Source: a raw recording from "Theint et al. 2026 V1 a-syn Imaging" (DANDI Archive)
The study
Lewy body dementias involve alpha-synuclein aggregates in cortical neurons and impaired visual perception. The authors inject primary visual cortex (V1) of Thy1-jRGECO1a mice with alpha-synuclein pre-formed fibrils, which seed aggregates, or a control solution, and image the awake mice through a cranial window over the following months.

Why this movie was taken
It is one of many recordings of spontaneous and visually evoked activity, and was not chosen for what it shows. This head-fixed mouse faces a black screen, with no visual stimulus, 2 months after injection; the file does not say which injection it got. Two-photon imaging of upper-layer V1; jRGECO1a brightens when neurons and their processes fire and does not report aggregates. Left: fluorescence. Right: same field, rise above each pixel's 30th percentile in this clip, 0% (black) to +67% (white); faint flickering grain is photon noise. The clip is 59.6 s from a longer recording (raw 10 Hz, 4 frames averaged, so 0.4 s per frame), 1.1 µm per pixel, smoothed and rigidly aligned; motion in depth and bleaching are uncorrected. Picture may be rotated or mirrored.

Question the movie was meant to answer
What spontaneous activity do V1 neurons and their processes show, where and when, without visual stimulation?

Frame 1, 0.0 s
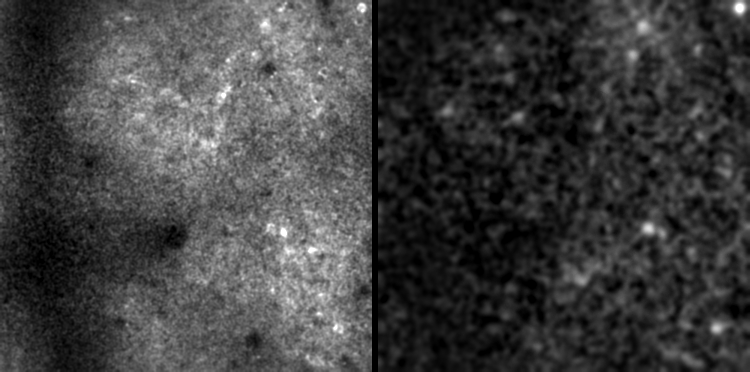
The upper layers of mouse V1 are a dense mesh of dendrites, axons and scattered cell bodies, and Thy1-jRGECO1a lines label mainly excitatory pyramidal neurons (PMC6181368). When these cells spike or receive strong dendritic input, calcium enters and the sensor brightens. In V1 of anaesthetised mice from these lines the signal halves in about 0.11–0.18 s (PMC6181368), so a 0.4 s frame can blend several spikes and a single transient can be over by the next frame. The grainy glow is probably neuropil, with compact bright spots and short beaded segments that could be small somata or dendrites crossing the plane. Some constant bright puncta may be sensor stored in lysosomes, which jRGECO1a is known for (PMC4846379). The dark round gaps and the broad dim band along one edge are probably blood vessels or their shadows.

With only a black screen, activity must come mostly from recurrent cortical circuits, thalamic input and arousal or movement signals. The recording asks whether it arises in isolated cells or in shared events. Alpha-synuclein seeds could alter that balance, but this animal's injection is unknown and aggregates are invisible here.

At this moment local activity is sparse. A few separate compact structures stand above their own baseline, most strongly one in a corner and a close pair mid-field, while one patch of neuropil near the edge is faintly raised. One frame cannot tell whether these signals are rising or decaying.

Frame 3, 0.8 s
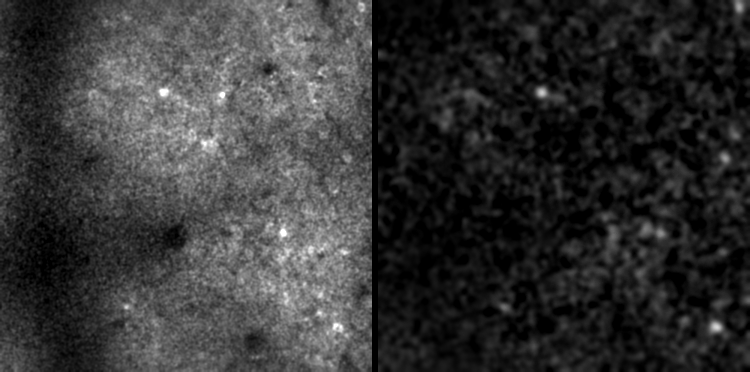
Activity stays sparse and passes between separate structures rather than recruiting the local network. The mid-field pair loses about half its signal by 0.4 s, while a compact structure in the upper field brightens sharply and is back near baseline by 0.8 s. A different one, on its far side from the corner, then rises to stand out. The corner structure stays bright at 0.4 s and weakens by 0.8 s. Near the opposite corner on that side, another remains raised throughout, strongest at 0.4 s, which fits a short burst or repeated firing.

The staggered timing argues against one shared volley, and the neuropil patch raised at the start also subsides. These are probably brief calcium entries in individual small somata or dendrites. A signal confined to a single frame is expected for a few spikes, because jRGECO1a in these mice can lose half its signal within 0.2 s (PMC6181368).

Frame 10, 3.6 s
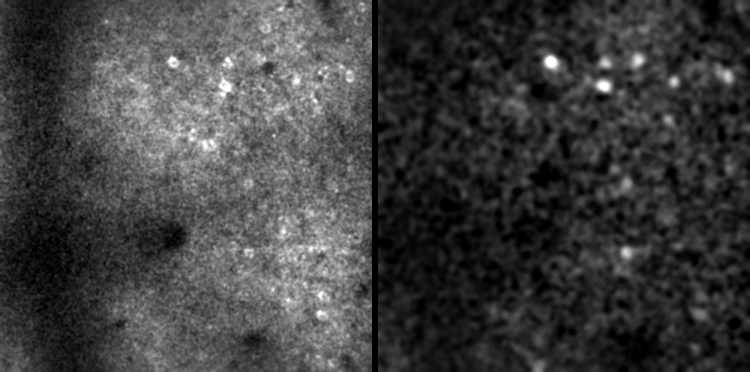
Firing now becomes locally clustered. By 3.6 s about half a dozen compact structures across one part of the upper field stand above baseline together, while neuropil around them rises only slightly. Two close neighbours were already weakly raised at 3.2 s; one then brightens strongly, and another nearby cell joins abruptly. Shared input from recurrent, thalamic or arousal pathways could recruit them, but one cluster could also be chance overlap. Almost all the change is gain, with no matching loss of other structures, which favours calcium entry over a change of focal plane.

Elsewhere, cells keep their own rhythms. The corner cell, quiet at 1.2 s, is bright again at 1.6–2.0 s and then drops, while a close neighbour fires at 2.4–2.8 s. The one near the opposite corner dims at 1.2 s, then is strong at 2.4–2.8 s and gone by 3.2 s, so the corner cell and this one both fire in repeated bouts. A lower-half cell stays raised from 2.8 to 3.6 s.

Several active structures now show bright rims with darker centres, as expected for somata whose nuclei largely lack sensor, which favours cell bodies over dendrites for these.

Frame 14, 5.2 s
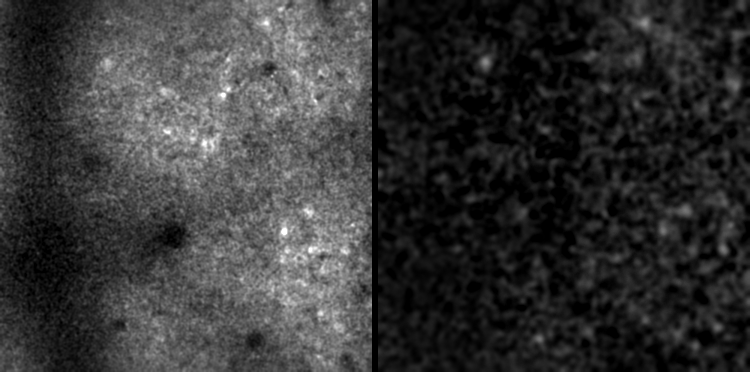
The clustered cells in the upper field stay active together for about a second, then the signal collapses. Most members persist from 3.6 to 4.4 s. The neuropil of the upper outer region stands about 7–8% above its slow trend at 4.0–4.4 s, against 0–3% in the lower half, so shared local drive now looks likelier than a momentary chance overlap. The cells still keep separate time courses: the cell at the cluster's inner end fades from 4.4 s, a small structure deeper in the field peaks at 4.4 s, and the strongest neighbour outlasts most others at 4.8 s. That cell probably fired a longer burst. The solitary cell in the lower half peaks at 4.0 s and is gone by 4.4 s.

By 5.2 s almost nothing stands above baseline, so firing in the visible cells has probably paused. The fine texture of the inactive tissue is unchanged and the same landmarks remain in view, so a move to another depth is not needed to explain the silence. The sensor decays fast enough for a burst to disappear between two frames.

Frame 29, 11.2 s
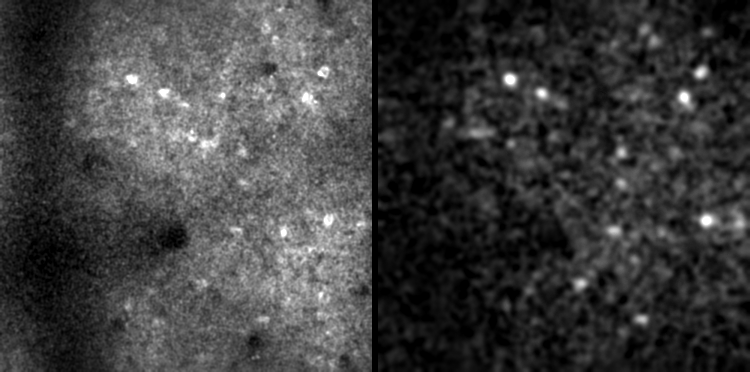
Activity recovers from the lull in steps, from a few independent cells to broad co-activation. A cell near the upper border fires at 5.6–6.4 s and four well-separated cells stand above baseline at 6.4 s; little is raised at 7.2 s. One upper-field cell then dominates in two bouts, at 7.6–8.4 s and 9.2–9.6 s, with its signal down to a quarter of the peak between them, so it probably fired repeatedly. A corner cell fires separately at 8.4–8.8 s. Two mid-field cells appear by 10.4 s and stay raised at 11.2 s.

By 11.2 s ten to fifteen compact structures, in both the upper and lower halves, are raised together, five of them strongly. This is wider than the earlier cluster and more than expected if the same cells fired independently, which fits common drive such as arousal, movement or recurrent input. Inactive neighbours remain among the active cells, so recruitment is selective. The tissue around them keeps its texture and few structures are lost, so real calcium entry is the better reading of the onset. The faint rise over the whole field is weaker evidence, because the shadowed band brightens too.

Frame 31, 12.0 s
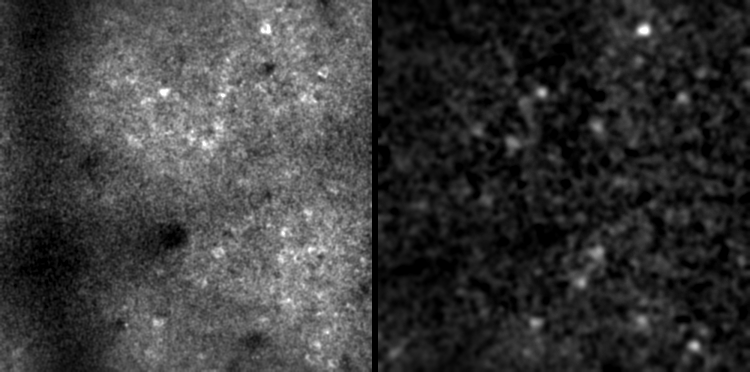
The shared activation breaks up within about 0.8 s, and its members switch off at different times. By 11.6 s the diffuse rise has weakened, and the strongest cells in the upper field's inner part and in the lower half have dimmed. A neighbouring pair near the outer edge stays strong, then fades by 12.0 s. Of the two leading inner cells, one is gone by 12.0 s and the other is still raised. Common drive was therefore probably brief, with each cell's own burst length setting how long its calcium stayed high.

One ring-shaped soma near the upper border, only faintly raised before, becomes the brightest cell at 12.0 s, so its firing probably peaks as the others decline. A few weaker structures in the lower half are raised too, some carried over and others new.

One member of the outer pair still shows its ring outline after its signal falls, which supports a real calcium decline. The surrounding texture also stays the same, so the turnover reflects different cells firing, not a different plane.

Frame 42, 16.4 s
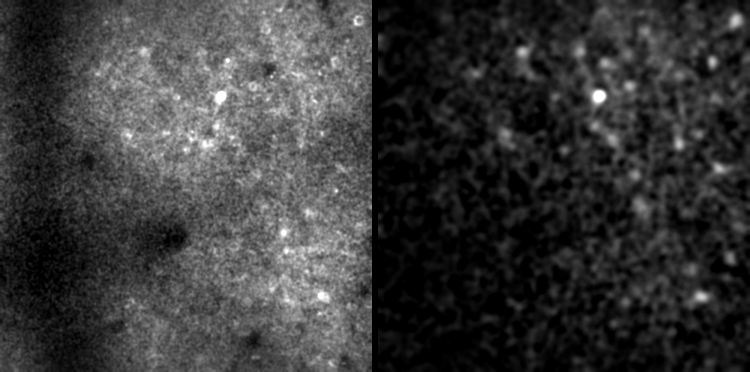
The network goes back to one-or-few-cell firing, then recruits a second broad group around one very active neuron. One inner cell of the earlier group peaks at 12.4 s, and a ring-shaped mid-field soma flares at 12.8 s and is quiet by 13.6 s. Three well-separated cells stand out at 14.4 s, and mainly one lower-half cell remains at 14.8 s.

At 15.2 s an upper-field soma, visible but not raised at 14.8 s, becomes intensely bright together with the ring-shaped soma about 55 µm away. The ring-shaped one fades by 15.6 s while the upper-field soma stays active to 16.4 s, probably in a sustained burst. Neuropil in the upper outer region is about 7% above its trend at 15.6 s and 6% at 16.4 s, more than in the lower half, which points to local input. By 16.4 s a dozen or more other structures join, mostly weakly and mostly in the same half of the field, more than independent firing would give. This order fits a growing shared input that drives one cell hardest; nothing shows that this cell triggers the others. Nearly all the change is gain in brightness, which favours real recruitment.

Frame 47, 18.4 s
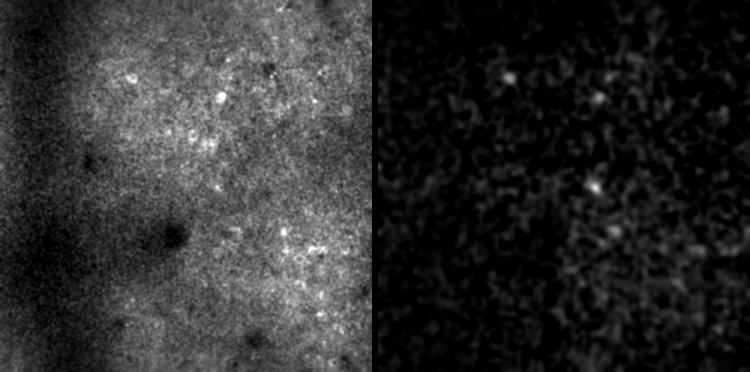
The broad recruitment ends within about 0.4 s, but its most active neuron soon lights up again almost alone. At 16.8 s most of the compact members have faded while the upper outer neuropil is still about 7% above its trend, against 1–4% elsewhere, so input to dendrites and axons there probably lingers after most somata go quiet. By 17.2 s that glow has weakened and three separate upper-field cells stand out.

The dominant neuron drops close to baseline at 16.8–17.2 s, is intense again at 17.6–18.0 s and is only weakly raised at 18.4 s. This new bout comes without a comparable neuropil rise or group recruitment, so its firing need not accompany a broad event, and nothing suggests it drives one. Two well-separated cells, one in the inner upper field and one mid-field, appear at 18.0 s and outlast its peak.

The neuron stays visible in the gap and the tissue around it does not change, so these are most likely two separate bouts; the sensor is fast enough to fall between them.

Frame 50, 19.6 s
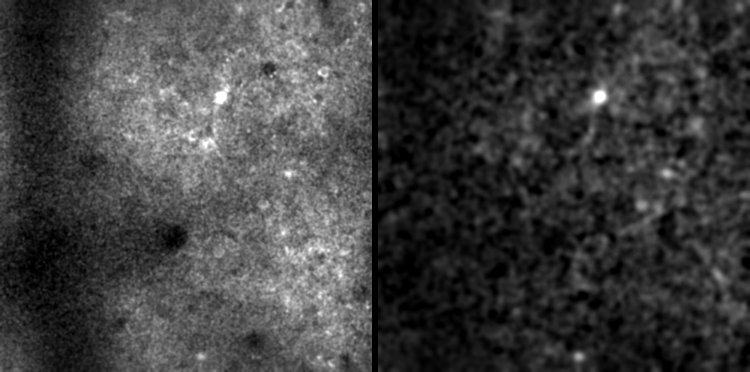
The dominant upper-field neuron fires strongly again, and for the first time its calcium can be traced into a process. It is only weakly raised at 18.8 s and near baseline at 19.2 s, then is intense by 19.6 s, with a thin, curved, weaker signal running from the soma toward the mid-field. This is probably a dendrite, with calcium entering as spikes propagate back from the soma or as synaptic input drives it, though an axon is possible. The same path is much less clear in the cell's earlier bouts, so invasion of the process probably varies from bout to bout.

Brightness rises by about 4–7% over the whole field at the same frame, and separate thin streaks appear in the lower outer region, probably processes of other cells. Neuropil in V1 does fluctuate together over hundreds of micrometres (PMC5519560), but here the shadowed band rises by about 5% too, so much of this may be a change in collected light or out-of-focus signal. Wider input is possible, yet few somata join.

Before it, the mid-field cell peaks at 18.8 s and fades by 19.6 s, while the inner upper-field cell is lost by 19.2 s.

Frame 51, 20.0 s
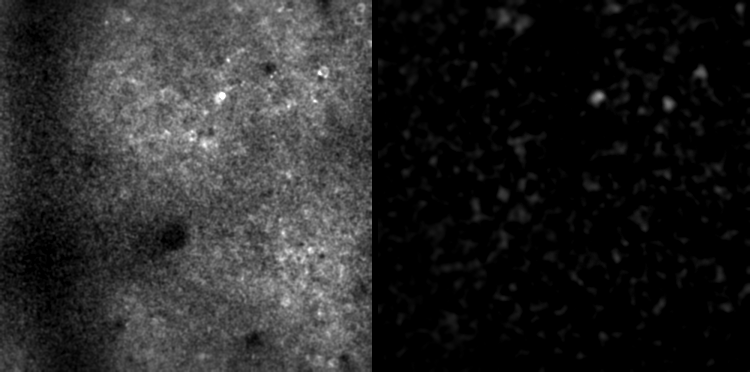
The dominant neuron's burst ends, leaving a few cells raised. It keeps a moderate calcium signal, about two thirds of the previous frame, consistent with decay or a little continued firing. Its process is no longer detectable. In other neurons thin dendrites clear calcium faster than the soma because they have more membrane per volume, which could explain why the process is lost first.

The faint rise in the mesh, the thin streaks in the lower outer region, and the raised mid-field and lower-edge structures all fade together. The mesh drops to about 8% below its slow trend, but the shadowed band falls by 5% and vessel interiors dim too. Much of the drop is therefore probably a field-wide change in collected light or out-of-focus signal, and it overstates how far neuropil activity fell. The fine texture of the tissue is unchanged, so these cells have not left the plane.

Two outer upper-field structures now stand out modestly, one of them at a ring-shaped soma already visible at 19.6 s. They are probably firing weakly.

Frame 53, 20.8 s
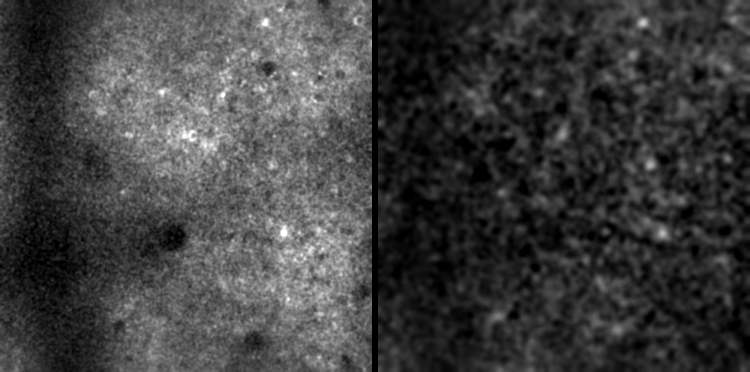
Identifiable cells are almost silent, even though the whole field brightens. At 20.4 s the dominant neuron has faded close to baseline, completing its decay, and one small mid-field structure flashes and is gone a frame later. By 20.8 s the mesh of dendrites and axons is about 5–10% above its slow trend. Only a few compact structures stand out, one near the upper border, one mid-field and one in the lower half, and the dominant neuron does not join.

Broad synaptic input could raise neuropil this way while leaving most somata below threshold, and V1 neuropil is known to fluctuate coherently across such distances (PMC5519560). However, the shadowed band and the vessel interiors, which hold little or no sensor, brighten in about the same proportion. A change in collected light or out-of-focus signal therefore explains most of this rise at least as well as a calcium event in the neuropil. The texture of the tissue does not change, so a shift in depth is not needed.

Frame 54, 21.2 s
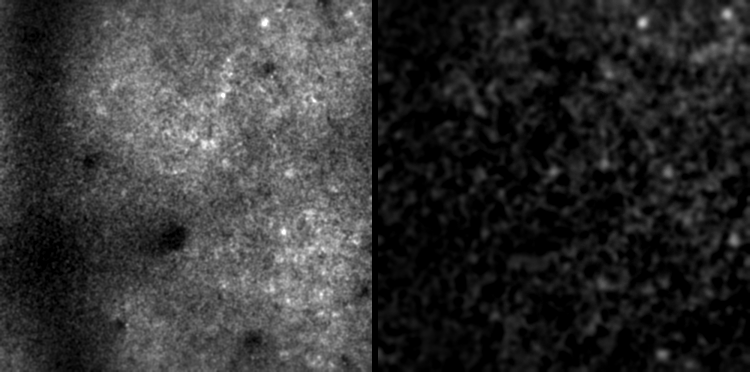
The field-wide brightening lasts only one frame, and activity narrows to two compact structures near the upper border. The mesh of dendrites and axons is back near its trend by 21.2 s, with a faint rise left mainly around the upper outer corner. The shadowed band returns with it. A real neuropil transient could end this fast with jRGECO1a, but one that rises and falls equally in vessels and shadow is more likely a change in light than in calcium.

One upper-border structure was already raised at 20.8 s and is slightly stronger now, which fits continued firing. The other, in the corner, brightens close to a ring-shaped soma seen a frame earlier and probably is that cell or a close neighbour firing. The mid-field and lower-half structures lose their signal, although a spot at the lower one remains visible, consistent with some real decline. A beaded chain in the upper field is visible without rising much, probably a process with steady fluorescence.

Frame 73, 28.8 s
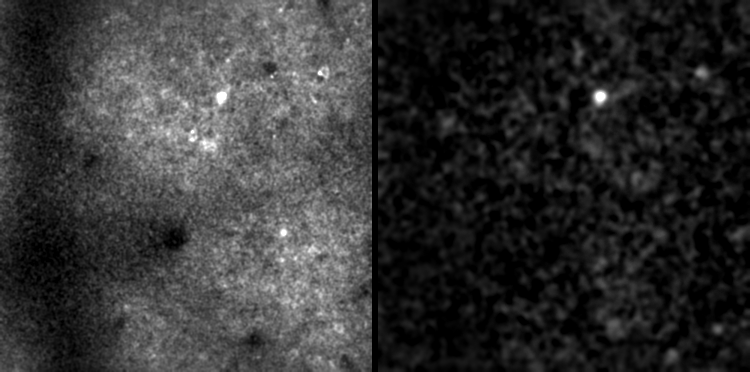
The network stays mostly in its sparse mode, with a few neurons firing in repeated bouts and one small local group. The dominant upper-field neuron fires at 22.4, 23.6 and 24.8 s, falling close to baseline between these peaks, then stays quiet until a strong bout at 28.8 s. Neuropil around it barely rises, so these bouts need no strong shared local input.

Others follow separate schedules. An inner upper-field cell is active at 22.4 and 23.6 s, a mid-field cell at 24.8 s, and a cell at the lower border at 24.0 s. The upper-border structure peaks at 22.8 s, fades, then brightens again by 26.4 s. An outer ring-shaped soma is modestly raised at 26.4, 27.2 and 28.8 s.

At 27.6–28.4 s an inner upper-field cell fires strongly at 28.0 s while three cells that were active together around 3.6–4.0 s are raised again. Reuse of part of the same set suggests they share input, although three cells in one minute is little evidence. During its quiet phase the dominant soma remains as a small bead in an otherwise unchanged field, so its silence is probably real.

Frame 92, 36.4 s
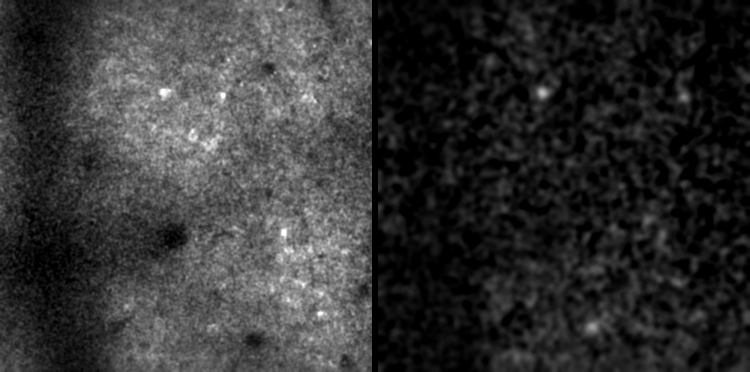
The network keeps passing activity among small, changing sets of neurons, with one broader burst at 33.2 s. The dominant upper-field soma ends its bout by 30.0 s, then fires again at 32.0 s together with the ring-shaped soma about 55 µm away that had also fired with it at 15.2 s. Little else stands out at 30.0 s, and several upper-field structures rise weakly at 31.2 s.

By 32.8 s activity favours the lower outer region, where one cell fires strongly, neuropil is about 9% above its trend against 2–6% in the other parts of the mesh, and a short streak, probably a process, is raised. This fits local shared input. At 33.2 s about a dozen structures in both halves are raised together. The outer ring-shaped soma leads, staying strong to 33.6 s with its dark nucleus visible. Two different cells lead at 34.0 s, then about half a dozen scattered ones at 35.2 s without a neuropil rise.

The whole field dims by about 7% at 35.6 s, shadowed band included, so that dip says little about neurons. One inner upper-field cell fires at 34.4–34.8 s and again at 36.4 s, when few others remain.

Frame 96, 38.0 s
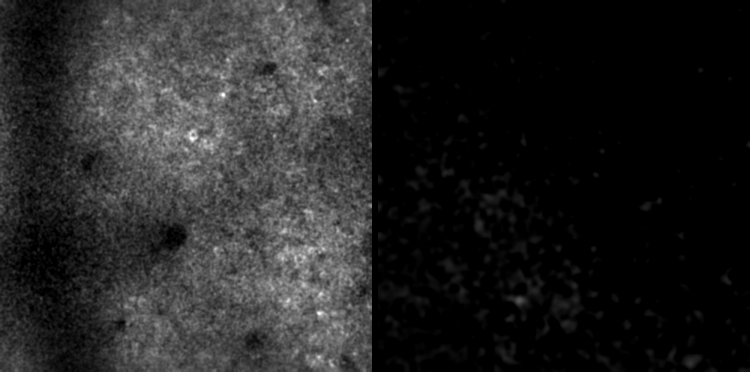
The network sinks into a deep lull as the few active neurons drop out and the neuropil falls to or below its own baseline. The inner upper-field cell loses most of its signal by 36.8 s, while a lower-half cell fades over 36.4–37.2 s, probably with a little continued firing since the sensor itself decays faster. A close pair in the outer field rises briefly at 36.8 s, two mid-field structures at 37.2 s and one weaker one at 37.6 s, with no wider recruitment.

The field dims unevenly. By 38.0 s the upper-field mesh is about 10–13% below its slow trend, while the shadowed band and vessel interiors are down only 4–5% and the lower inner field about 2%. Part of the fall is therefore probably a change in collected light, but the extra loss in the upper field could reflect less synaptic or arousal-related drive there. One upper-field soma has a clear ring and dark nucleus at 38.0 s without being raised, and the texture around it is unchanged, so the cells are probably quiet rather than out of focus.

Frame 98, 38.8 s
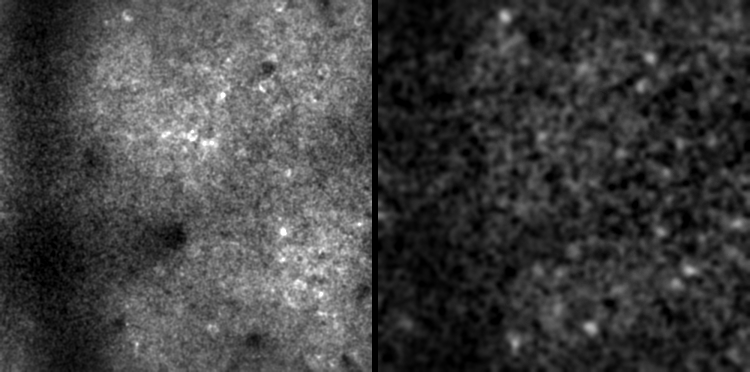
The field brightens again after its lull, but only a scattered handful of cells respond weakly. At 38.4 s the mesh of dendrites and axons is back near baseline, with one compact structure beside an upper-field vessel standing out. By 38.8 s the mesh is about 10–12% above its slow trend, and several weak, separated structures join: a ring-shaped soma near the upper border, a close pair in the lower outer region and two in the lower half. No cell responds strongly and there is no tight cluster.

Returning synaptic or arousal-related drive could raise the mesh this way. But the shadowed band brightens by about 10% and the vessel interiors by 10–17% in the same frame, so most of the rebound is probably a change in collected light or out-of-focus signal. The same somata and beads stay in view, and the ring-shaped soma that was clear at 38.0 s is still there, so the plane has not visibly moved. The vessel-side structure persists across both frames, which favours real calcium entry in that cell.

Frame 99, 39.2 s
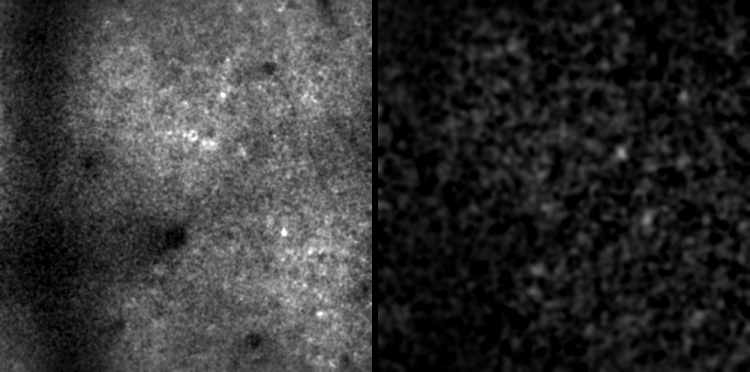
The field-wide brightening subsides within one frame and the scattered cells go with it, leaving a quiet network. The mesh of dendrites and axons falls from about 11% above its slow trend to about 2–6% above it, which is its usual level and not a return to the depth of the 38.0 s lull. The upper-border soma, the vessel-side structure and the lower outer pair lose their signal together.

The shadowed band falls in parallel, from about 10% to 5% above trend, so the shared part of this change is probably light collection or out-of-focus signal. The somata that lost their signal most likely stopped firing, since the central beads, the ring-shaped soma that was clear at 38.0 s and a bright lower-half spot stay visible in an unchanged field.

One mid-field structure runs against the trend. It was weakly raised at 38.8 s and is now the strongest signal, which favours real calcium entry, probably from a short isolated burst. Two fainter structures appear too weakly to call firing from one frame.

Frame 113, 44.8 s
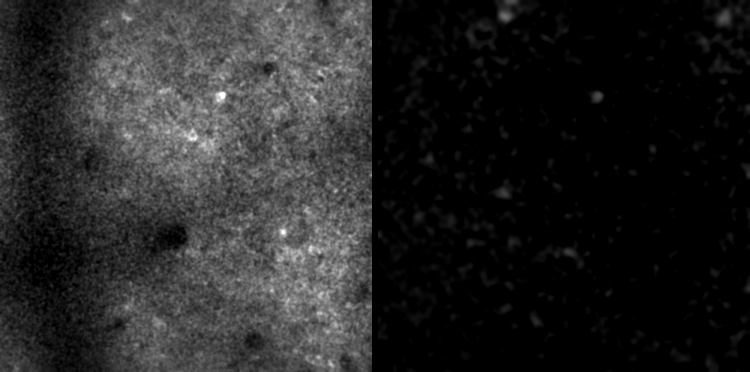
V1 stays sparse at first, then a broader group fires at 42.4 s before activity thins again. Several upper-field structures rise at 40.0–40.4 s and are mostly quiet by 41.2 s. The dominant upper-field neuron flares at 42.0 s with the ring-shaped soma that was quiet at 38.0 s; both had also fired together at 15.2 and 32.0 s, so they may share input. By 42.4 s about a dozen structures, mostly in the upper field, are raised together, six of them clearly. The field as a whole hardly brightens, so this recruitment is selective and probably real firing rather than a change in light.

The dominant neuron is near baseline at 42.8 s and both somata are raised again at 43.2 s, which makes a second short bout. A mid-field cell stays active through 42.8 s as a weak inner upper-field group appears. By 44.0 s, other cells lead.

At 44.8 s almost nothing stands out beyond a weak signal in the dominant soma and a few structures near the upper border. The mesh is about 5–6% below its trend, shallower than the 38.0 s lull, and the shadowed band and vessel interiors dim by 3–7%, so this dip need not be neuronal.

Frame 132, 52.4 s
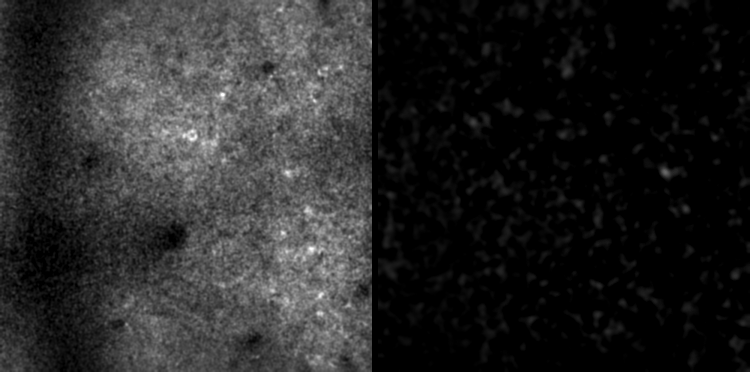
V1 fires in small, separate bouts of selected cells, with quiet gaps between them. A lower-half cell fires strongly almost alone at 45.2–45.6 s, and an upper-field cell leads at 46.0 s. The dominant upper-field neuron fires strongly again at 46.8–47.6 s, at 47.2 s alongside a more intense lower outer cell, an inner upper-field structure and a few weaker ones. Their wide separation and the weak neuropil response argue against strong local drive. The whole field then dims for one frame at 48.0 s, shadowed band included.

After a lull at 48.8 s, the dominant neuron is active at 49.2 s. An upper outer cell rises weakly at 50.0 s and strongly by 50.8–51.2 s, joined at 51.2 s by a close neighbour and a bright mid-field cell. This gradual local recruitment probably reflects real firing, perhaps from shared input. The ring-shaped soma quiet at 38.0 s joins modestly.

The mid-field cell stays strong to 52.0 s, so it fired for about a second, and only it retains a weak signal at 52.4 s, consistent with calcium decay. The ring-shaped soma remains sharp but not raised, favouring real quieting there. The other landmarks stay in view, so the lull is probably real.

